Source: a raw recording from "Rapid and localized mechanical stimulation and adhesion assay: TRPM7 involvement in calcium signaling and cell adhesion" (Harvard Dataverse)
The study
The authors vibrate the soft gel beside cultured human umbilical vein endothelial cells (HUVECs) with a glass probe and follow intracellular calcium. One series varies the gel coating, and so adhesion; another compares TRPM7 siRNA with non-targeting siRNA.

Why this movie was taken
It is one of many recordings in the coating series, made to compare fully coated, sparsely coated and uncoated gels. Here the 20 kPa polyacrylamide gel had 5% of the normal fibronectin and no crosslinker; no siRNA; 37 °C. Left: DIC. Right: same field, YPet/ECFP ratio of the Cameleon calcium sensor (higher = more calcium; log scale, blue ≤1.5, cyan 2.0, green 2.7, yellow 3.7, red ≥5). Brightness follows sensor fluorescence; colour in dim areas is unreliable. 40x widefield, no scale bar. 17 unevenly spaced frames: 1-5 at 0-120 s, every 30 s; 6 at 263 s, 7 at 268 s, then every 10 s to 368 s. During the 120-263 s pause the probe was set about 6 µm from the cell edge, briefly vibrated (about 207 Hz) and lifted. The vibration is not filmed and the probe position not logged. Channels smoothed and background-subtracted; no bleach or drift correction.

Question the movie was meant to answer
Does the calcium ratio differ before and after the vibration on this coating and, if so, where and for how long?

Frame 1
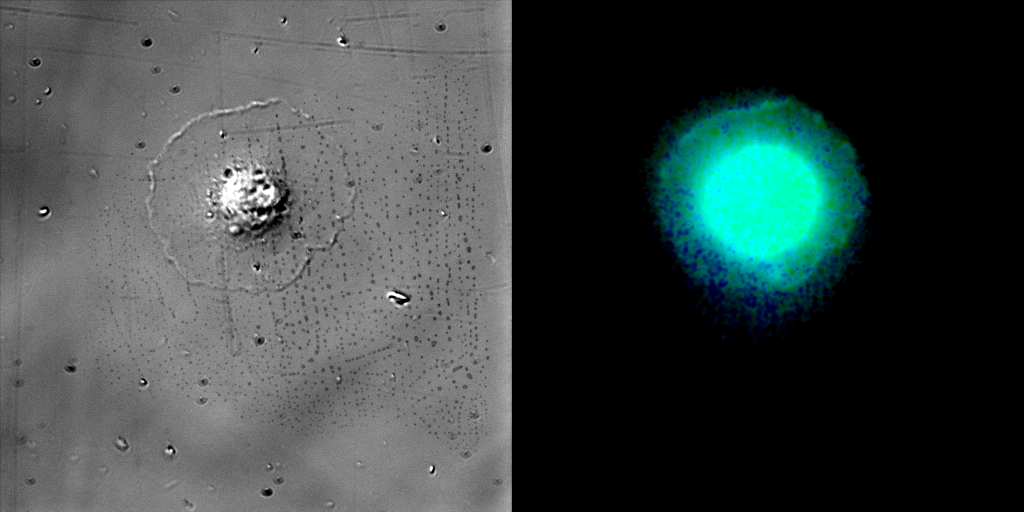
This is a single endothelial cell, a type that lines vessels and senses mechanical force, gripping a soft gel. Its integrins bind fibronectin and link it to actin, so gel movement can pull on the cytoskeleton and membrane. Endothelial cells normally keep cytosolic calcium near 100 nM by pumping it out and into the ER. In other work, stretch opens channels in the plasma membrane, with TRPM7 the candidate in this study, and ER release can amplify the entry. Cameleon reports the result: calcium-bound calmodulin folds onto its partner peptide, raising FRET from ECFP to YPet. Here fibronectin is sparse and not crosslinked to the gel, so vibration may transmit less force; the experiment asks whether calcium still rises.

Before stimulation, the cell has nevertheless spread, with a thick, granular body around the probable nucleus and a broad, thin lamella ending in a scalloped, ruffled margin. Its nearly circular outline shows no clear front or rear, perhaps because few firm anchor sites stabilise a direction. The ratio across the thick body is nearly uniform, slightly above 2, consistent with resting calcium, though uncalibrated. The lamella holds too little sensor for its patchy ratio to show local calcium signals. One frame cannot show whether this baseline is steady.

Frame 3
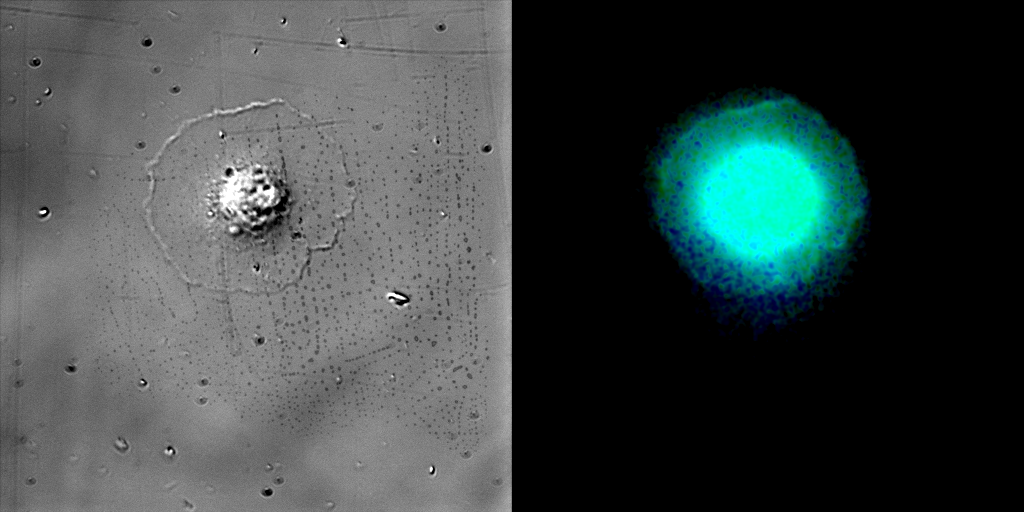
The cell is holding its calcium near rest before any stimulation, so influx and leak are probably being balanced by the pumps that export calcium or return it to the ER. This is the third frame, so by the recording schedule about 60 s have passed. Over that time the ratio across the thick body stays close to 2.1, with no spike, wave or local rise. It dips about 2% between the first two frames and then recovers slightly, so there is no steady fall in calcium and no sign yet of progressive sensor bleaching. A slight excess on the body's right is present throughout, so it belongs to this cell's resting map or to the optics. Oscillations shorter than the 30 s sampling could be missed.

The margin remains active: its ruffles change shape, most clearly along the right and lower-right edge, while the overall outline barely moves. Actin polymerisation is probably pushing the membrane out locally as retraction pulls it back, with little net spreading. The cell therefore ruffles without a detectable calcium rise in its body, a useful baseline for later comparison.

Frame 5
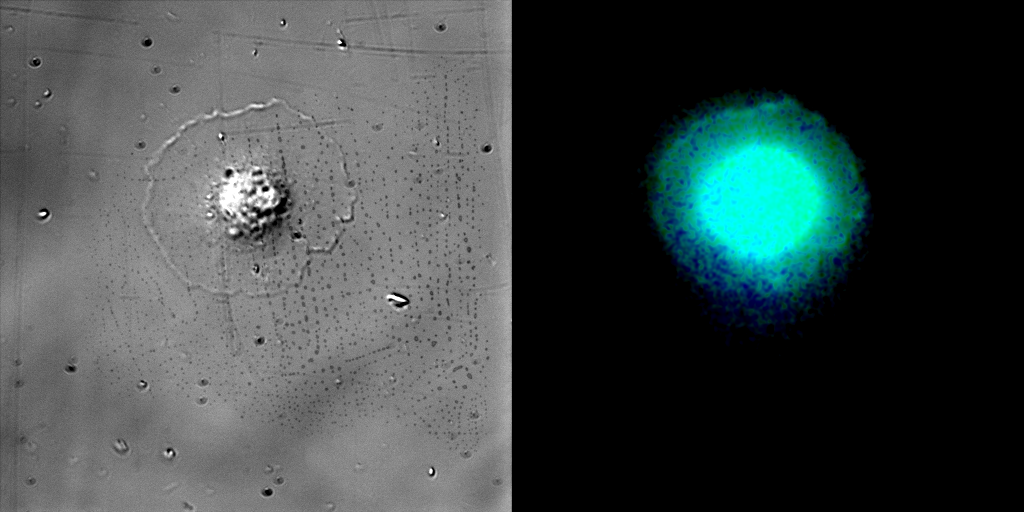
The cell reaches the end of its unstimulated baseline with calcium still near rest, so entry and removal remain balanced. This is the fifth frame, about 120 s by the schedule and the last before vibration. The thick body holds a ratio of about 2.09, the same as 30 s earlier, with no spike or spreading rise. The small early dip has not continued, so neither calcium nor sensor bleaching is pulling the baseline steadily down, and a later change of more than a few percent would stand out.

The lamella is still remodelling. On the right margin, just above the notched lower-right lobe, a membrane fold has thickened and moved outward by about 2 µm since the third frame, and the upper-left edge has crept out by about a micrometre since the start. The lobe itself has barely advanced: most of its apparent shift is the whole sample moving about 1 µm. Local actin assembly is probably outpacing retraction at the advancing fold, perhaps where the membrane has found a usable foothold. No calcium rise in the body accompanies it, though the dim outer lamella could hide a local one.

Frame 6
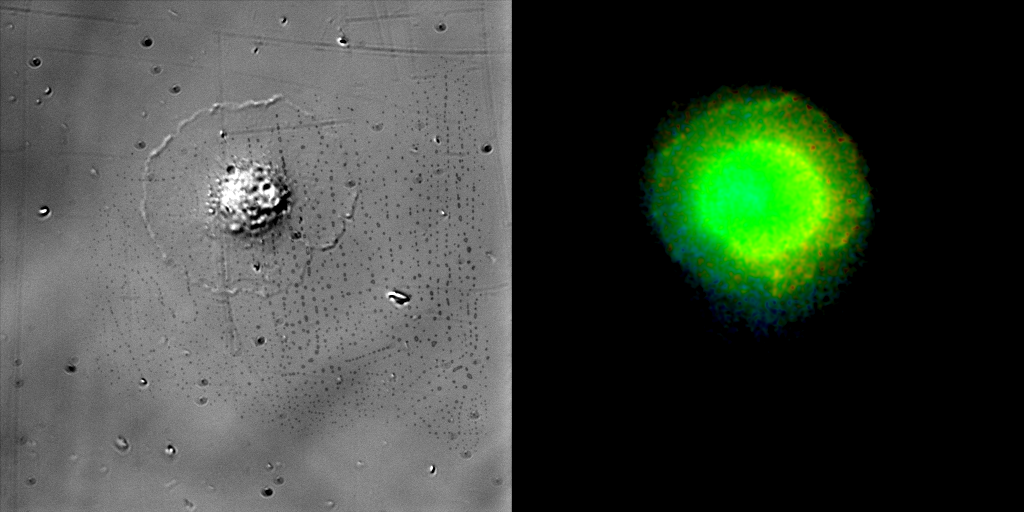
The cell's cytosolic calcium is now well above rest, so entry or release is outrunning, or has recently outrun, the pumps. This is frame 6, 263 s by the schedule and the first after vibration. Ratios across the thick body have climbed from about 2.1 to roughly 2.5-3.2 after a flat baseline, and bleaching could not raise them this way. The sparse coating therefore did not prevent a rise, although the stimulus was unfilmed and a spontaneous transient is possible.

The rise leads at the periphery. The body's rim and the adjoining lamella are up about 50% along the whole right side and below, and about 35% on the left, while the middle, just left of centre, is up only about 20-25%. This suits entry through the plasma membrane, because a thin lamella has much membrane for little volume and the thick centre fills later; buffering there could add delay. A nuclear barrier is less likely, since nuclear and cytosolic calcium equilibrate quickly in other cells (PMC8467696, PMC1950097). The onset was missed.

The cell remains spread, and its left and upper-left edge lies 1-2 µm further out in places than before the pause. The lower margin has changed from one clean line to a broken, partly doubled one, and the upper-right margin is fainter, so edge folds were remodelled or flattened during the gap. No gross retraction is seen, so detachment is an unlikely cause.

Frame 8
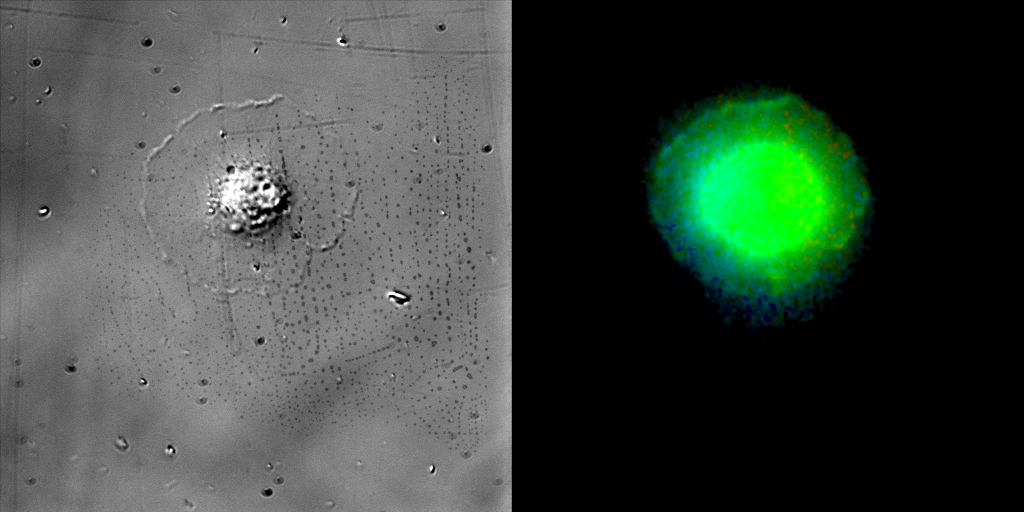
The cell's calcium load first grows and spreads inward, then removal gains the upper hand. Five seconds after the first post-vibration frame, the body's average ratio has risen from about 2.8 to 3.1, the highest of this recording so far. The upper-right side, already among the highest regions, climbs to about 3.6, and the slow centre catches up with the rim. The left rim and the lower lamella are already falling. Ten seconds later, at 278 s by the schedule, the body averages about 2.6, the upper right 2.8 and the left side 2.4, still above the resting level near 2.1.

Diffusion from the rim can fill the centre, but it cannot make the upper right exceed every earlier level, so further entry or ER release probably occurred there, unless the sensor was still catching up with calcium already present. In other work on vibrated HUVECs, responses that crossed the cell needed both extracellular calcium and IP3-driven ER release (PMC3203865); the ratio here cannot separate them. SERCA and plasma-membrane pumps, with diffusion and buffering, probably drive the fast fall. A fixed channel mismatch cannot explain a gradient that changes within 5 s. The body barely changes shape, so the swing needs no visible contraction or detachment.

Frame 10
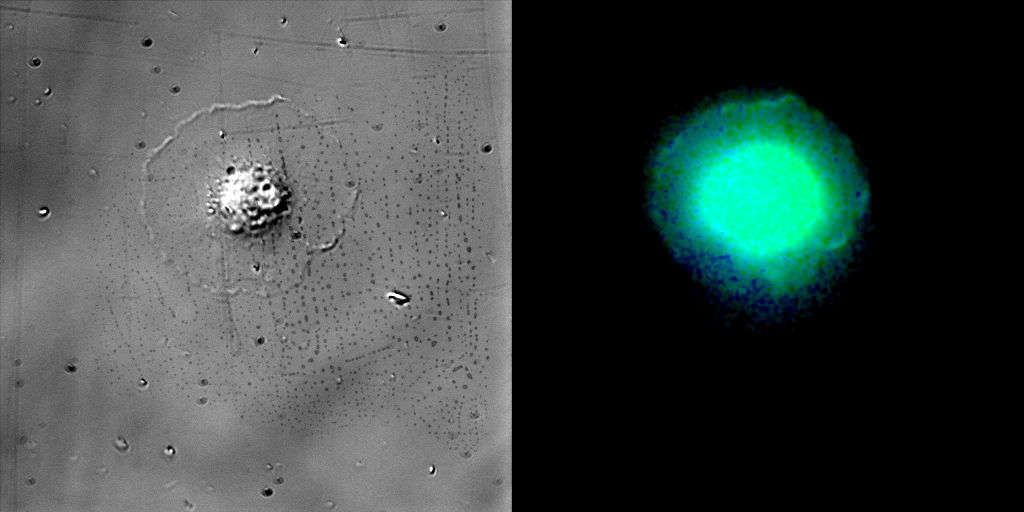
The cell has cleared most of its calcium load, so removal now clearly exceeds entry and release. At 288 s by the schedule, ten seconds after the last note, the ratio across the thick body had already dropped from about 2.6 on average to roughly 2.25. By 298 s it has eased only slightly further, to about 2.2, roughly 5% above the pre-vibration level of 2.09. A steep fall that then flattens fits pumps that slow as calcium nears rest, with the influx or ER release largely over, though SERCA and plasma-membrane export cannot be told apart here.

The former high side falls most, probably because diffusion and pumping erase the gradient once its source stops. By 298 s the right-left difference is nearly back to the slight excess seen before vibration. No new local rise appears.

As calcium falls, the fold on the lower-right lobe thickens and stands out more strongly, while the outline holds. Calcium and ruffling may be linked, as entry through STIM1-ORAI1 supports ruffling in other cells (PMC5428229), but this margin also ruffled at rest, so the timing alone cannot show it. Recovery involves no visible contraction.

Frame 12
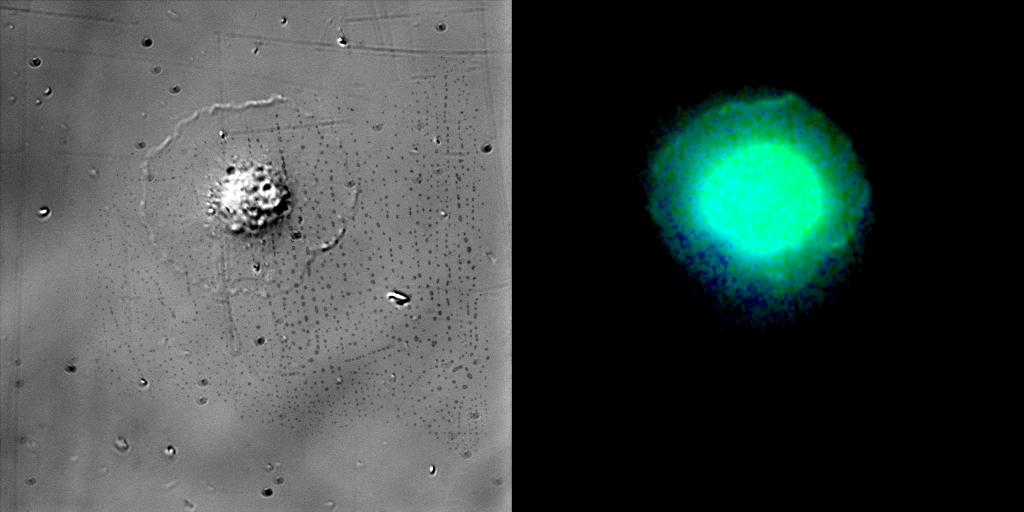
The cell now holds its calcium nearly steady, with entry and removal back in approximate balance. This is frame 12, 318 s by the schedule, and over the last 20 s the average ratio across the thick body has stayed at about 2.19-2.20. The fast clearance has therefore given way to a plateau, and no second rise follows, so neither continued influx nor repeated ER release is evident at this 10 s sampling.

The body's right side remains faintly higher than its left, but nearly the same difference was present before vibration. It is therefore mostly this cell's resting map or a small channel mismatch, and gives no good evidence of residual entry on that side. The plateau lies about 5% above the last baseline frames; YPet bleaching would lower the ratio, so it would not create that excess, although the sensor is uncalibrated.

The fold along the lower-right lobe keeps strengthening, and the crease at the notch beside it is weakening. Actin remodelling at the margin is thus continuing, more markedly than before stimulation at this spot, while the outline holds and the cell stays spread.

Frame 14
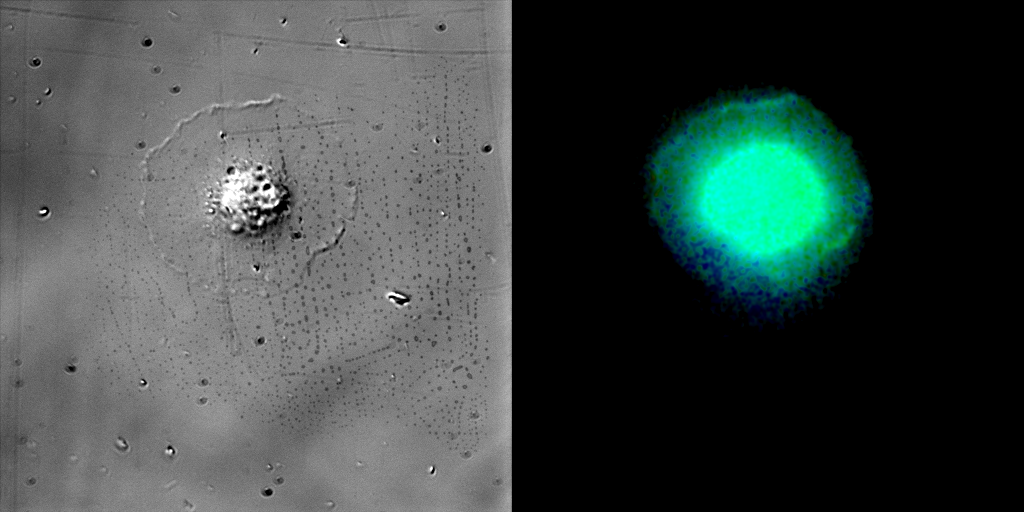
The cell stays on its post-stimulus plateau, with calcium entry and removal close to balanced about 70 s after the highest local ratio seen. This is frame 14, 338 s by the schedule. The ratio across the whole thick body edges up by about 2% at 328 s, to 2.24, and then mostly back to 2.21. Single-frame steps of this size also occurred between the first two baseline frames and in an unresponsive cell on an uncoated gel, so it does not count as a second transient. The lack of further decline suggests that the fast clearance is finished, and that the cell has settled slightly above its earlier rest.

The lower-right ruffle keeps reshaping. Its thick fold is now about as prominent as at any time so far, and the crease at the notch has gone, leaving the lobe and lower margin joined in one smooth edge, probably through actin turnover. The sensor signal there forms a continuous band, with a slightly high ratio, but a folded membrane holds more sensor, and movement between the two channel exposures could distort the ratio. It is therefore weak evidence for local calcium entry. The rest of the margin holds, so the cell remains spread.

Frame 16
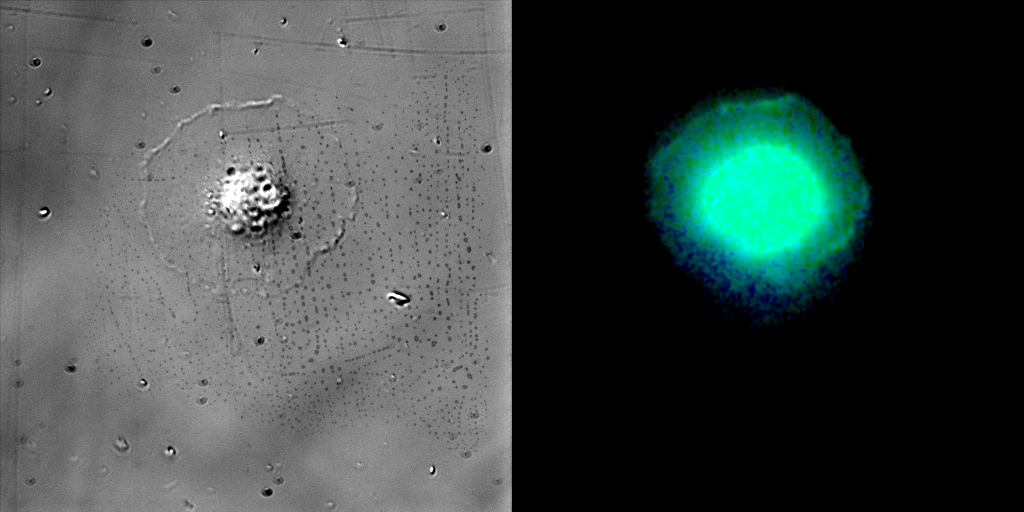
The cell remains on its post-stimulus plateau, so calcium entry and removal still nearly cancel about 90 s after the highest local ratio seen. This is frame 16, 358 s by the schedule. The thick body stays at roughly 2.1-2.3 and is now almost even from side to side; the small differences between frames are no larger than before. No second transient appears, and the level does not fall further. The cell may therefore have settled at a slightly higher set point, though a small residual leak or sensor drift could look the same.

The lower-right ruffle has relaxed: its thick fold thins into a fainter, more scalloped edge, probably as actin there disassembles or the raised membrane settles back. Its distinct sensor signal becomes more diffuse as the fold flattens, which favours fold thickness or movement over local calcium entry as the source of the earlier slightly high ratio. The rest of the margin holds its position, so the cell's sparse adhesions still support the spread shape.

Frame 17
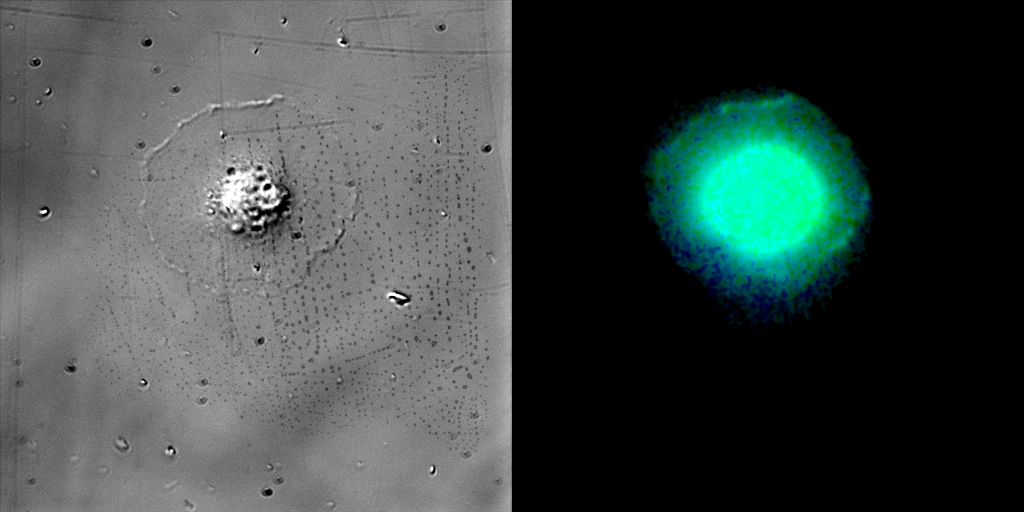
The cell ends the recording with calcium entry and removal still close to balance. In this last frame, the thick body remains at an average ratio of about 2.19, with no second transient. The very faint left-low, right-high difference matches the one present before vibration, so it is not evidence of renewed entry. The lower-right fold goes on thinning and breaking into weaker segments, probably as its actin turns over, while the outline holds, so the cell's adhesions still support its spread shape.

Overall, this sparsely coated cell had higher calcium after the vibration than before. The rise reached the whole body, led at the rim and was strongest on the right. It peaked, among the filmed frames, 5 s after imaging resumed, and most of it cleared within the next 20-30 s. The full duration is unknown because the onset was missed. Mechanically opened channels, perhaps with ER release, are a plausible source, but this recording cannot identify TRPM7 or exclude a spontaneous transient. The ratio ends about 5% above its baseline, so full recovery was not reached or rest has shifted slightly.

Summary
This endothelial cell keeps cytosolic calcium low by balancing entry and ER release against export and reuptake. Its integrins can pass gel movement to actin and membrane, where mechanically opened channels might admit calcium. Earlier work on vibrated HUVECs found that cell-wide rises need extracellular calcium, stretch-activated channels and IP3-driven ER release (PMC3203865). Times follow the schedule.

From 0 to 120 s the cell rested: Cameleon's ratio in the thick body stayed at about 2.1, flat after a 2% dip between the first two frames, while the margin ruffled with little net spreading. At 263 s, after the unfilmed vibration, the ratio was about 2.5-3.2, highest around the rim, especially the whole right side and below, and lowest in the middle. At 268 s the body average peaked at about 3.1: the centre had filled in and the upper-right side reached about 3.6, while the left rim and lower lamella were already falling. Clearance, probably by SERCA and plasma-membrane pumps, brought the body to about 2.25 at 288 s and 2.2 by 298 s. It then averaged 2.19-2.24 to 368 s without another transient. The cell remained spread, so the transient required no visible contraction or detachment.

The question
The movie answers partly. Calcium was clearly higher after the vibration (frames 6-8, 263-278 s) than before (frames 1-5). The rise covered the whole body and the readable inner lamella, leading at the rim, and was strongest on the right, peaking at the upper right; the outermost lamella is too dim to read. Most of it cleared within 35 s of frame 6 (frames 9-10), leaving a plateau about 5% above baseline (frames 11-17). The onset fell within the pause, so total duration and true peak are unknown. Without the probe position or a sham control, neither direction from the probe nor causation can be established. A spontaneous event is a real alternative: another cell on this coating (2011-04-27_FN-D1-C1) showed a body-wide rise from about 2.1 to 2.6 before any vibration, gone within 60 s. One cell cannot show how coating affects the response; among companion recordings, a fully coated cell reached the top of the ratio scale, a same-dish sparse cell rose only to about 2.2, and of two uncoated cells one showed no rise and the other a local one.

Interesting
First, the rise led at the rim, and the centre caught up within 5 s while the upper right climbed above every earlier level. Entry through the membrane of the thin periphery, with diffusion inward, could explain the filling; the extra upper-right rise suggests further entry or ER release there, though sensor lag is possible. I am fairly sure of the pattern, but unsure why. Fast imaging through the stimulus, with external calcium removed or ER stores emptied, would separate these.

Second, the plateau stays about 5% above a flat baseline, and YPet bleaching would push the ratio the other way. The same-dish sparse cell also stayed above its baseline, while the unresponsive uncoated cell did not, so the pause alone need not cause it. It could reflect residual entry or a changed set point; confidence is moderate that the offset is real, low about its cause, because it is small and uncalibrated. Longer recording, sham controls, bleach correction and end-point calibration would test it.

Third, the margin was remodelled around the transient. Already at 263 s the lower margin was broken and partly doubled, the upper-right margin fainter, and the left edge 1-2 µm further out in places. A fold on the lower-right lobe then thickened from 288 s, was strongest around 338-348 s, and thinned by 368 s. Debris on the gel stayed as sharp as in the first frames, so a focus shift is an unlikely explanation, but the margin also ruffled at rest, so a link to calcium or gel movement is only possible. Actin and membrane reporters imaged in z-stacks, with and without calcium buffering, would test it.

